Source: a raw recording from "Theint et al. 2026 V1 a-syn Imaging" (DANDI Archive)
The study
Lewy body dementias involve alpha-synuclein aggregates in cortical neurons and impaired visual perception. Thy1-jRGECO1a mice were injected in primary visual cortex (V1) with alpha-synuclein pre-formed fibrils, which seed aggregates, or a control solution, then imaged awake through a cranial window over the following months, at rest and while viewing gratings.

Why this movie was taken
It is one of many recordings collected to measure how alpha-synuclein pathology affects spontaneous and visually evoked activity. Awake head-fixed mouse 329, 4 months after injection, black screen, no visual stimulus; V1 upper layers, 200 µm deep. The file does not say which injection it received. jRGECO1a is a red calcium indicator that brightens in neurons and their processes when they fire; it does not report aggregates. Left: fluorescence, fixed contrast. Right: rise above baseline (dF/F against each pixel's 30th percentile), black 0% to white +78%; faint flickering grain is photon noise. Pixels 1.1 µm. The clip is about 1 min of a roughly 5 min recording: 150 frames, 0.4 s apart, each averaging 4 raw frames (10 Hz), so brief events are blurred. Frames are rigidly aligned and smoothed; motion in depth remains and bleaching is uncorrected. It was not chosen for its content.

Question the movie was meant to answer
Which neurons or processes, if any, change in calcium signal without visual stimulation, when, how often, and separately or together?

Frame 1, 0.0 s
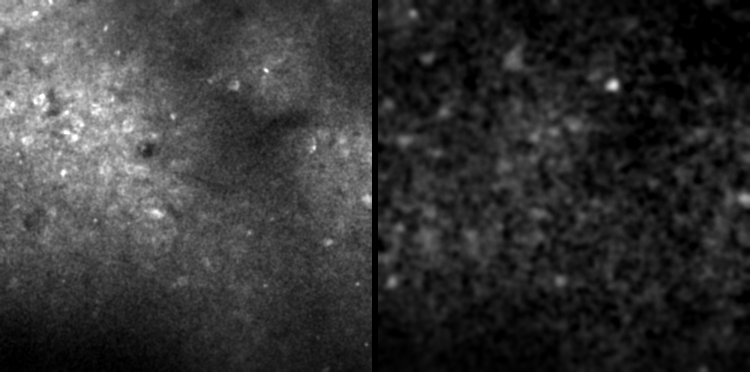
This is a patch of upper-layer visual cortex, probably layer 2/3, where Thy1-driven jRGECO1a labels mainly excitatory pyramidal neurons. When such a neuron spikes, voltage-gated channels admit calcium, the indicator binds it and brightens within tens of milliseconds, then fades as calcium is pumped out. In layer 2/3 of V1 in other Thy1-jRGECO1a mice, under anaesthesia, the signal halves in about 110–180 ms (PMC6181368), so a short burst can come and go within one or two of these 0.4 s frames. Several somata appear as rings because the indicator is largely kept out of the nucleus; the haze between them is neuropil, the mesh of dendrites and axons, including light from above and below the plane. Dark spots and bands lacking labelled cells are probably blood vessels or their shadows, and the dim margins probably reflect uneven labelling or optical access.

With the screen black, activity must come from recurrent cortical circuits, thalamic and long-range input, and arousal or movement. The study asks whether synuclein pathology alters this activity, but this animal's injection is unknown and aggregates are invisible here.

At the start the network is sparsely active over modestly raised neuropil: one soma beside the dark band is clearly above its baseline, as is a cell at the lateral edge of the field, and a tapered, pyramidal-looking profile is weakly raised. Most labelled cells sit near baseline, so resting brightness does not mean firing.

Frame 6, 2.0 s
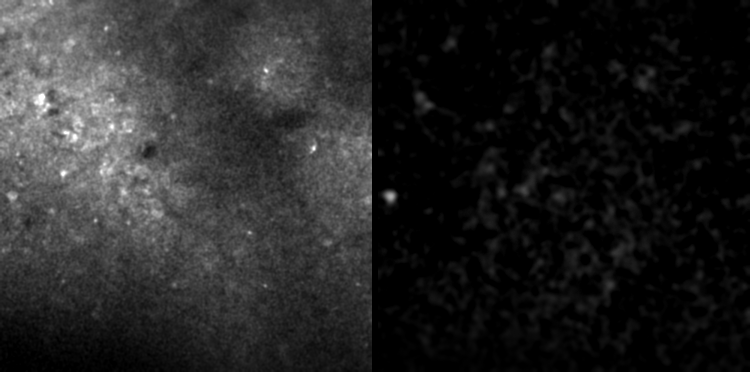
Single neurons fire briefly, one after another, while the shared background activity ebbs. The soma beside the dark band peaks about 90% above the field's background at 0.4 s, halves by 0.8 s and is near baseline by 1.2 s, the course expected when a short burst stops and jRGECO1a releases its calcium. A soma at the cluster's lower edge is raised at 1.2–1.6 s and gone by 2.0 s, when another at the field's edge rises abruptly.

The plane of tissue is effectively steady. Small bright puncta and the outlines of inactive cells keep their place and contrast, so cells that come and go are best read as neurons whose calcium changes, with their outlines fading because a dim resting cell hardly stands out from the mesh. The puncta are perhaps dendrites seen end-on or indicator trapped in lysosomes.

Neuropil falls by 2.0 s to about 6% below its usual level, and the number of raised somata falls with it from about five to two. Fewer active axons and dendrites would do that; no population-wide burst occurs yet.

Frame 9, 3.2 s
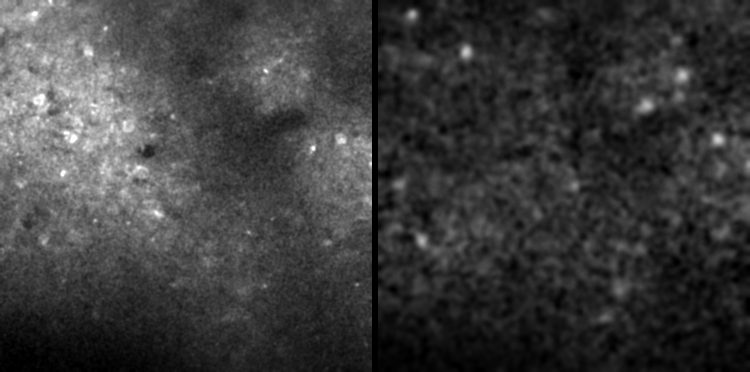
Shared input probably arrives here: neuropil climbs from about 6% below its usual level at 2.4 s to about 10% above it at 3.2 s, across the whole field, and the number of raised somata goes from one to about eight. Since neuropil pools calcium from many dendrites and axons, this is the first bout in which mesh and cells rise together, perhaps linked to arousal or movement, which were not recorded here. The fixed puncta do not brighten with it, so a change in collected light cannot explain the rise.

Different cells join at different moments. A few somata are raised at 2.8 s, and at 3.2 s most of the bright ones are new, scattered from the upper edge to beyond the dark band. Near the lateral punctum one soma drops from about 50% to 14% as a neighbour about 20 µm away rises to about 50%. A fall of that size in 0.4 s suits this indicator's quick decay, so two neighbouring cells bursting in turn is the simpler reading. The bout recruits a loose set of neurons, not all of them at once.

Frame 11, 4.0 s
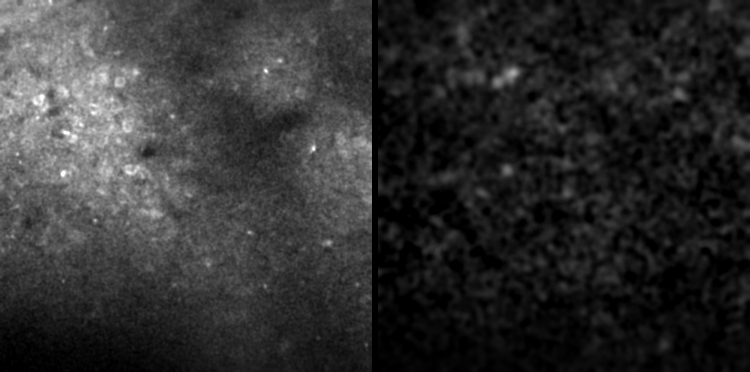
The shared bout subsides within about 0.8 s: neuropil is still raised at 3.6 s and back near its usual level by 4.0 s, as input to many dendrites and axons stops and their calcium is cleared.

The somata recruited at 3.2 s decay in the same graded way. The one near the upper edge goes from about 51% to 42% and then 14%, and the one beside the lateral punctum from about 52% to 33% and 11%. The punctum itself stays constant, so the cell's profile vanishes because its calcium falls, not because the tissue has moved.

New cells take over even as the mesh quiets. A soma below the central dark spot is raised at 3.6 s and a little weaker at 4.0 s, when two somata above it rise, one to about 50%. Each probably fires its own short burst. Individual neurons are therefore not simply copying the mesh: some join the shared bout and others fire just after it.

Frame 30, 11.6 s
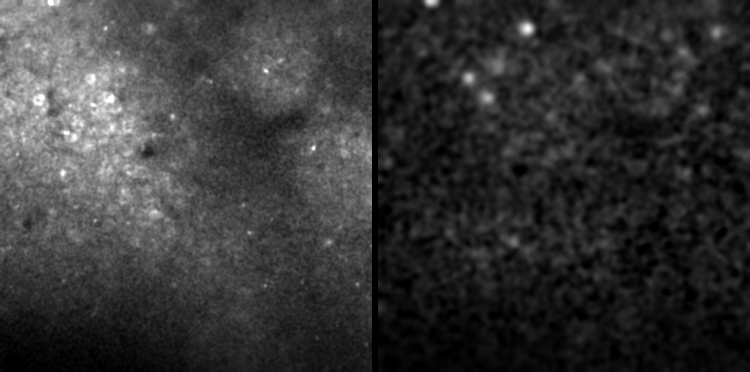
The network passes a short lull at 4.8 s and then enters a longer active spell: neuropil stays mostly at or above its usual level from 5.2 s, highest at about 6.0–7.6 s and again at 10.4–11.6 s, with two to ten somata raised in each frame.

Particular neurons fire repeatedly among changing companions. A soma near the upper edge rises to about 60% at 8.0 s, declines step by step to baseline by 10.0 s and bursts again at 11.2–11.6 s. A soma in the patch beyond the dark band is briefly raised at 6.4 s and again at 9.2 s, then decays over 0.8 s. The plane of tissue is steady, so separate spontaneous bursts explain these repeats.

At 6.0–7.6 s a pyramidal-looking cell at the cluster's lower edge rises, dips and rises more strongly, with signal tapering away from the soma at 6.4 s, as backpropagating spikes into a dendrite could produce; it is back to baseline by 8.0 s. Two neighbouring cluster somata are raised together at 11.6 s. Shared input seems to lift the mesh while each cell keeps its own timing.

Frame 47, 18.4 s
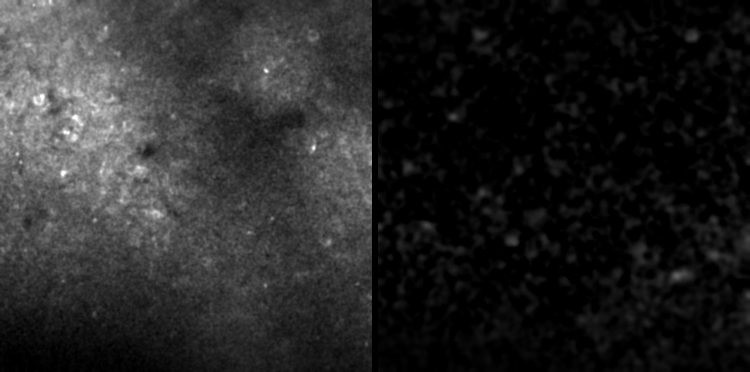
Neuropil and somata come apart here. At 15.2 s the mesh is raised over the whole field while almost no soma stands out, so shared input is probably exciting axons and dendrites without making these cells fire. By 18.4 s neuropil has fallen below its usual level.

Earlier, activity is local. The soma near the upper edge keeps firing to 13.2 s and clears by 14.0 s. In the cluster, firing passes from the pair to a neighbour at 12.8 s and on to another cell at 13.6 s, which then fades through about 88%, 57%, 32% and 18%, the gradual decay of a real burst. Around it at 13.6–14.4 s about five to eleven somata are raised, mostly in the upper cluster, where the neuropil is also highest, so part of the patch is recruited without the rest.

From 16.0 to 16.8 s widely separated cells join: the field-edge cell, a soma beyond the central dark spot, which reaches about 90%, one near the upper edge and one in the lower field. They decay at different rates, and the upper cell stays raised until about 18.0 s. This looks like loose recruitment followed by independent clearance.

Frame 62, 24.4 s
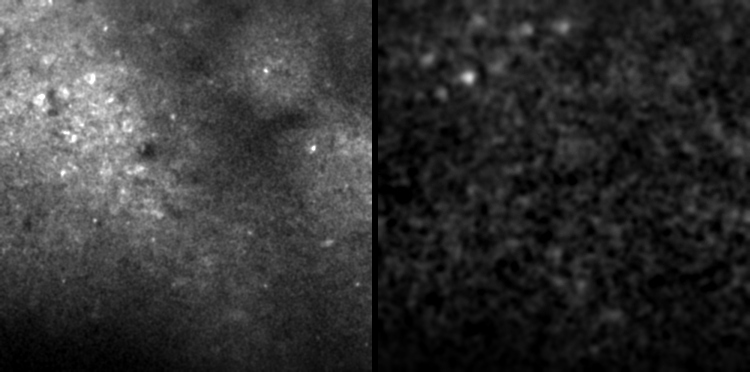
The network swings between shared activity and near silence: neuropil rises above its usual level at 20.4 s, falls to 13% below at 21.6 s, recovers within 0.4 s at 22.4 s, drops to 15% below at 23.2 s and is up again by 24.0–24.4 s. Somata follow it, with about 12 and 14 raised at the two peaks and one and none in the troughs. The fixed puncta hold their brightness throughout, so these are probably real changes in the calcium of axons and dendrites, driven by input that starts and stops abruptly, and not movement of the tissue.

Cells clear at different rates. A soma in the upper cluster is intense at 20.4–20.8 s and fades through about 50%, 33% and 32% to baseline by 23.2 s, then fires again at 24.4 s. One above the central dark spot falls from about 94% to 23% within 0.8 s and bursts again at 22.4 s. A lower-field soma begins at 19.6 s, before the mesh rises.

Two of these cells, more than 150 µm apart, are raised in both bouts, while others join only one, so shared input recruits an overlapping but not identical set each time.

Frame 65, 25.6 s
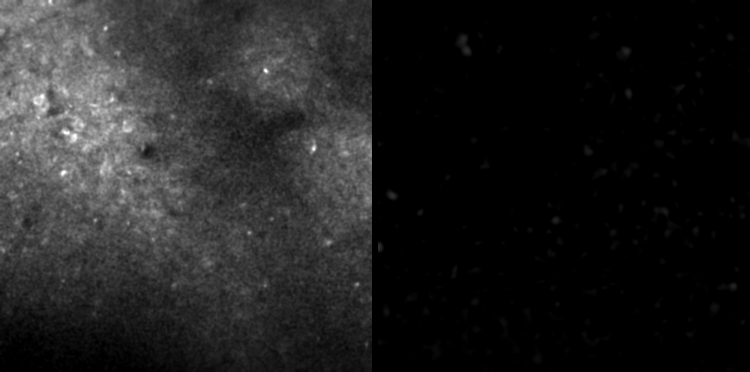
Another shared bout peaks at 24.8 s and stops: neuropil goes from about 8% above its usual level to 3% below at 25.2 s and 10% below at 25.6 s, and raised somata fall from about eight to one and then none. The fixed puncta do not dim, so this is probably the input ending and calcium leaving many axons and dendrites together.

The soma in the upper cluster that fired at 24.4 s drops from about 56% to 23% and then to baseline by 25.2 s. That matches the indicator's decay after a single short burst, and its resting profile fades simply because its calcium does.

A soma at the edge beyond the dark band appears abruptly at 24.8 s, is still about two-thirds as bright at 25.2 s and is almost gone by 25.6 s. This fast rise and graded fall suits a short burst within the shared bout. By 25.6 s the patch is nearly silent, which is as informative as the bout: in this state few cells fire without shared input.

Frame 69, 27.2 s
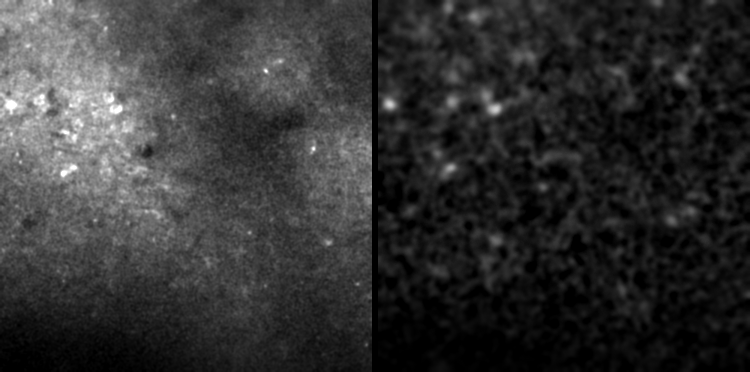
Shared input starts another bout after about a second of quiet. Neuropil sits about 10% below its usual level to 26.4 s with only one or two weak somata, rises to 2% above it within 0.4 s at 26.8 s across most of the field, and holds at 27.2 s. Raised somata increase with it, from about one to six and then eight.

Individual cells then build up on their own schedule while the mesh is nearly level. The field-edge cell, beside the cluster, begins at 26.8 s and strengthens by 27.2 s. In the cluster, a soma touching another raised one goes from baseline to among the brightest in one frame. Calcium accumulating as each cell bursts explains this well, and the outlines sharpen because active cytoplasm now stands out against a dark nucleus. Other cells and the puncta keep their places and outlines.

A thin curved structure beside the central dark spot is weakly raised at 27.2 s, perhaps a dendrite of one active cell, though it is too faint to be sure.

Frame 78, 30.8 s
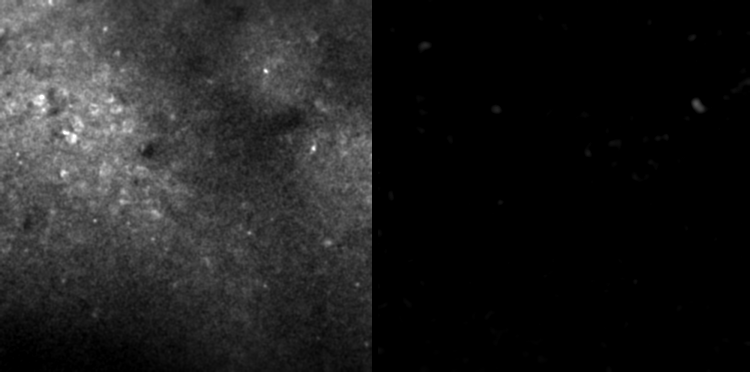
Neurons on both sides of the dark band fire in turn, and a shared bout then ends very abruptly. The 27.2 s group does not persist: the field-edge cell and the bright cluster soma both stay raised to 28.0 s and decay by 28.4 s.

Beyond the band other cells take over. A soma near the field's edge peaks at about 92% at 29.2 s and is down to about 20% in the next frame, while another near the upper edge of the cluster bursts in the same frame. The ring-shaped cell near the upper edge fires several small bursts from 28.8 s and a larger one at 30.4 s. A cell near the band builds up over four frames to about 94% at 30.0 s. At 30.4 s neuropil rises as well and about 12 somata are raised.

By 30.8 s neuropil has dropped 18%, the largest fall so far, and only one or two somata remain. The bright puncta do not dim, so light collection and depth are unlikely causes. Such a fall is fast but possible if shared input stops at once. The cell near the band decays more slowly, through about 80% and 34%.

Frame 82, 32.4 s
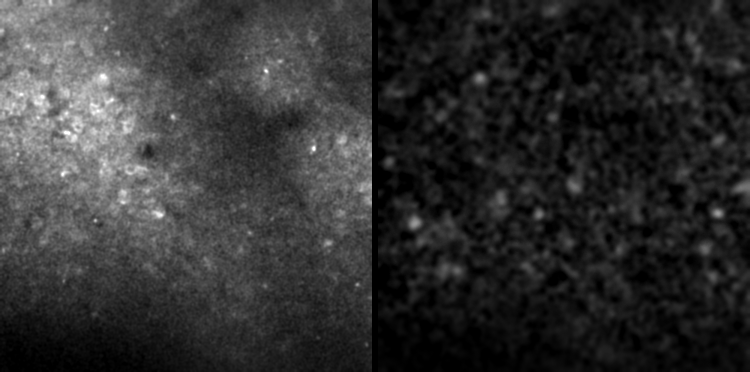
The network is quiet for about a second and then enters another bout. Neuropil falls to about 16% below its usual level by 31.6 s, with practically no soma raised, while ring-shaped cells, dark profiles and puncta all stay as they were. This is probably real silence: the shared input has stopped. The cell near the dark band, still raised at 30.8 s, clears through about 12% at 31.2 s to baseline.

At 32.0 s neuropil begins to recover, first in the patch beyond and around the dark band, and a few scattered somata appear with it, including one toward the cluster's lower margin and, weakly, the ring-shaped cell. They neither clearly lead nor clearly lag the mesh at this frame rate.

By 32.4 s neuropil is a little above its usual level everywhere and about ten somata are raised. A rise of some 19% in 0.8 s, uneven at first and then general, suits input that reaches one part of the patch before the rest.

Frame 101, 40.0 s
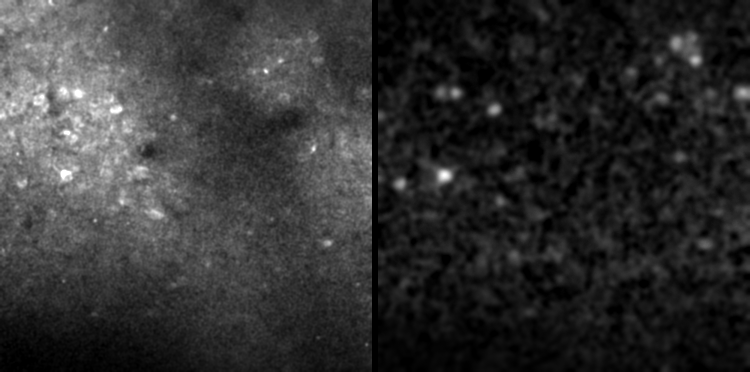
The shared bout continues to about 35.6 s with strong somata, and then individual neurons fire against quieter neuropil. At 32.8–33.2 s about 11 somata are raised, among them one above the central dark spot at about 80% and one beyond the band at about 99%. A soma near the lateral edge (82%, then 68% and 27%) and one in the upper cluster follow at 34.4–35.6 s, and about 13 are raised at 35.2 s.

By 36.0 s the mesh has subsided, and one soma below the central dark spot stands far above it. At 37.2 s the ring-shaped neuron near the upper edge beyond the band becomes very bright, with its nucleus dark and a short process about 20 µm from its centre brightening too. It stays intense to 38.0 s, then decays through 92%, 56% and 20%. A cell at the far edge bursts at 37.2–38.0 s, so two distant neurons are active at once. A cluster soma fires weakly at 34.8 s, strongly at 38.4–39.2 s, nearly clears at 39.6 s and fires again at 40.0 s.

By 40.0 s neuropil rises once more with several scattered somata.

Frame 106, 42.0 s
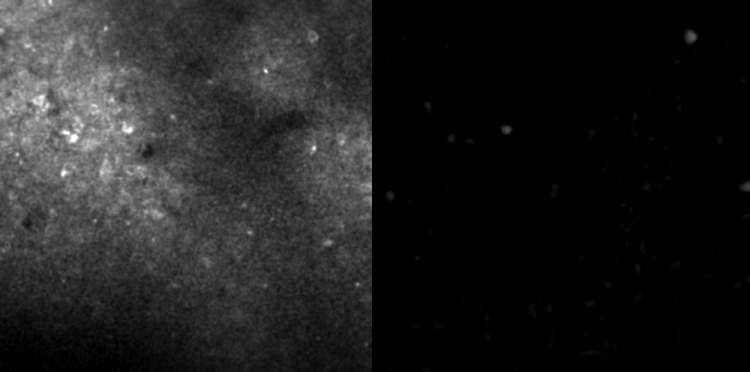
The ring-shaped neuron near the upper edge beyond the dark band keeps firing: it stays modestly raised from 40.4 to 41.2 s and bursts again at 41.6 s, to about 91% with its nucleus dark, while the surrounding neuropil is near or a little below its usual level. Few companions join it, so this is separate firing.

The group raised at 40.0 s clears. The strongest soma in the bright cluster falls from about 48% to 17% in 0.4 s and then to baseline. That is close to what bursts here usually do, dropping to somewhat under half in one frame, so clearance is enough to explain it. A compact spot between the cluster and the upper patch appears only at 41.2 s, as a single brief event. The streaks at the lateral edge are probably alignment artefacts, not neurites.

By 42.0 s neuropil drops to about 11% below its usual level over the whole field, while the puncta keep their brightness. Shared input has probably paused. The ring cell is decaying but still above baseline, and a weak soma above the central dark spot is just visible.

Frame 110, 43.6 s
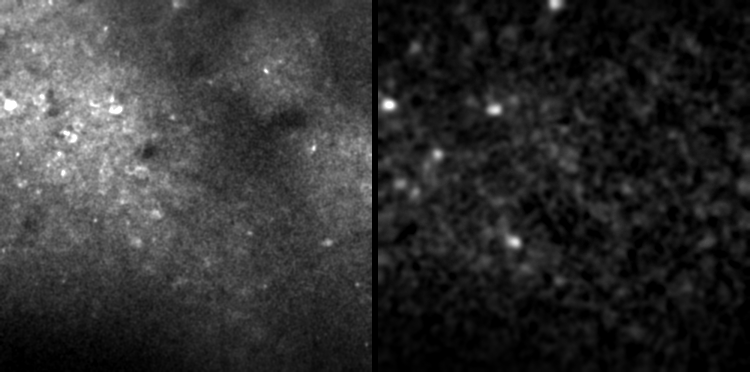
Shared input probably resumes, and several neurons burst one after another over it. Neuropil recovers from about 11% below its usual level at 42.0 s to slightly above it at 42.4 s and then holds, while four to eight somata are raised in each frame.

The ring cell near the upper edge beyond the dark band bursts again at 42.8 s, is faint at 43.2 s and gone by 43.6 s, a decay that clearance explains; its outline fades because a resting cell barely stands out there.

Other cells then take over. A cluster soma on the side toward the central dark spot builds from 42.8 to 43.6 s, and one at the upper edge rises in steps to about 60%. A lateral soma peaks at 43.2 s and halves by 43.6 s, when the field-edge cell becomes intense. A soma well below the dark spot jumps to about 70% in one frame, as a short burst would. The rises are staggered over about a second, so shared input seems to make firing likelier without fixing when each cell fires.

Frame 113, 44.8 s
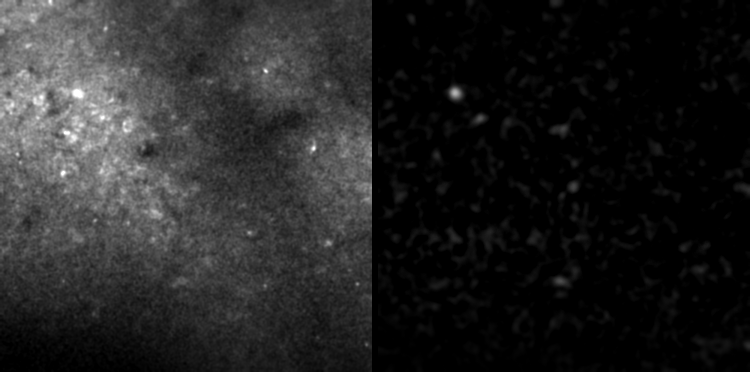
The scattered bout winds down by calcium clearance as neuropil fades stepwise to about 6% below its usual level by 44.8 s. The field-edge cell holds through 44.4 s and falls to about 11% at 44.8 s, with a dim ring left at its site. A soma in the bright cluster peaks at 44.0 s and decays through 46% to 17%, while the upper-edge soma strengthens to about 94% before falling to 39% and 13%.

Two other cells clear sooner. The cluster soma nearer the central dark spot drops from about 48% to 18% and then to baseline, and the soma below the spot from about 70% to 24% and 8%. These falls match the usual decay of bursts here, so both were probably real firing and not cells leaving focus.

Lower in the field, a soma rises from 43.6 s to about 52% at 44.4 s and halves by 44.8 s. At 44.8 s another cluster soma fires abruptly while neuropil is falling, so it is probably a separate burst and not part of the shared bout.

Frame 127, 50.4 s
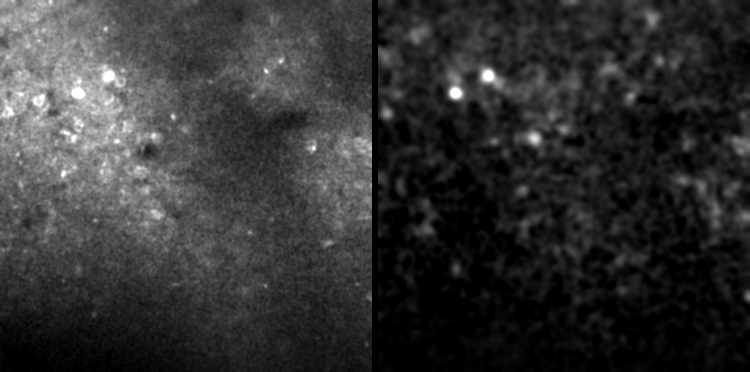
A strong shared bout begins at 50.4 s: from no raised somata at 50.0 s about 19 appear, the most so far, as neuropil goes from about 6% below its usual level to 5% above it. The mesh rises most around the cluster and beyond the dark band and least toward the lower margin. Two cluster somata about 40 µm apart become intense, and a third rises above the central dark spot, so shared input drives a few cells very hard.

One of the pair is the cluster soma that fired at 44.8 s. It clears by 45.6 s, when neuropil reaches about 13% below its usual level, then fires again from 46.0 s while the mesh is still about 9% down, the clearest case of one neuron firing in an otherwise silent patch. It fades to 47.6–48.4 s before returning at 50.4 s.

The ring cell near the upper edge beyond the band is raised at 46.8 and 48.4 s but only faintly at 47.6 s, as repeated short bursts would appear. The strongest soma at 49.6 s falls from about 70% to 12% in 0.4 s, quick but within reach of this indicator.

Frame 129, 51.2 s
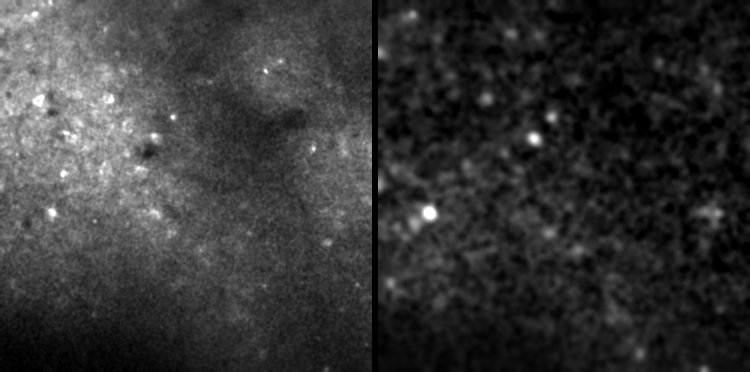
Firing is handed from one small set of neurons to another as shared input pulses twice. Neuropil slips back at 50.8 s and then rises to about 6% above its usual level at 51.2 s, now including the lower field, with raised somata going from about four to eighteen.

Both intense cluster somata fade: one halves by 50.8 s, the other holds a little longer, and both are down to about 12% by 51.2 s. Calcium clearance is enough to explain this. A weak signal left nearby belongs to a different, ring-shaped cell.

The soma above the central dark spot stays raised while neuropil dips and brightens further to about 78%, so it is firing on its own as well as with the bout. A compact profile next to it, visible at rest, rises with it and stays up; it could be a small cell or a dendrite cut across.

At 51.2 s a soma at the cluster's lower edge jumps from baseline to about 110%. The same site was active at 6–7.6 s and at 39.6 s, so a resident neuron has burst again; it has not drifted into the plane.

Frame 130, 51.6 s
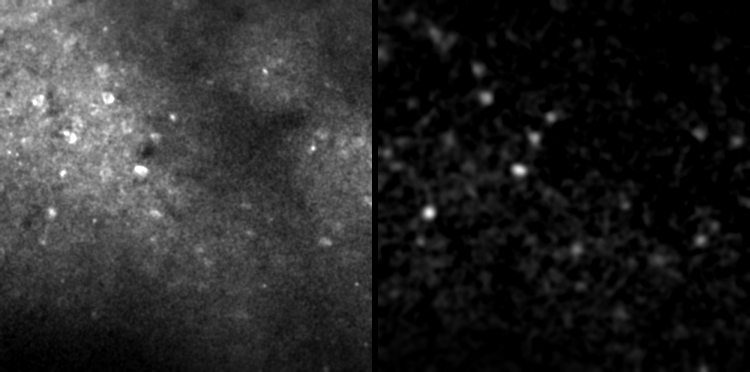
One soma just below the central dark spot starts a burst as its neighbours wind down, another handover within the active set. It goes from about 18% to 64% by 51.6 s while neuropil falls back, more beyond the dark band than in the lower field. The same site fired at 36.0 s, so this is a resident neuron bursting again.

The cluster's lower-edge soma stays strong but is down by about a quarter, which suits calcium beginning to clear or a few further spikes. The soma above the dark spot also weakens, from about 78% to 50%, and the compact profile beside it holds at about 40%.

About a dozen somata are still raised although the mesh is falling. The bout therefore outlasts its shared input in the cells, with each neuron's own last spikes and clearance setting when it ends. The active cells overlap in time but neither start nor stop together.

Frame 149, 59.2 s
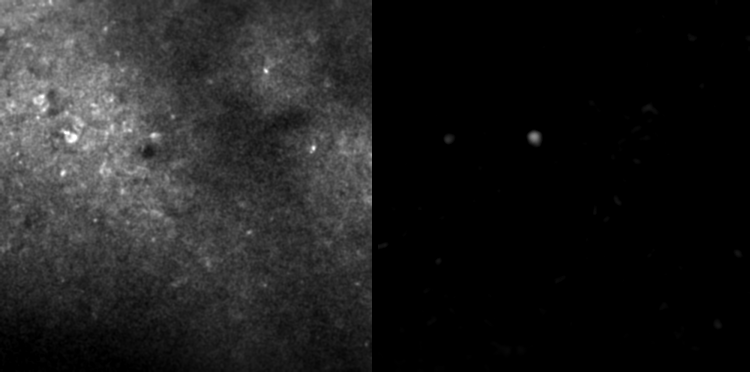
One neuron above the central dark spot fires for several seconds, the most sustained signal in this clip, while two distant cells join it. It first falls to near baseline at 52.0 s, then reaches about 114% at 52.8 s and stays near 100% to 55.6 s. It sinks to about 43–51% at 56.0–56.4 s, recovers to 90–130% until 58.8 s and is at about 54% at 59.2 s. Since the indicator clears within a second, this needs renewed spiking. Short stubs beside the soma brighten weakly with it, as proximal dendrites would.

A lower-field soma about 160 µm away is raised from 53.2 to 58.4 s, and one at the far edge for most of that time. Both also dip at about 55.6–56.4 s, so these cells probably share input, although the neuropil hardly shows it. The cluster's lower-edge soma fires separately at 53.2, 54.0 and 57.2 s. The soma below the dark spot peaks at 52.0 s and decays to 52.8 s.

The adjoining dark profile broadens slightly, perhaps a change in vessel calibre, while puncta and outlines hold. By 58.8–59.2 s neuropil is about 15% below its usual level and nearly every other cell is quiet.

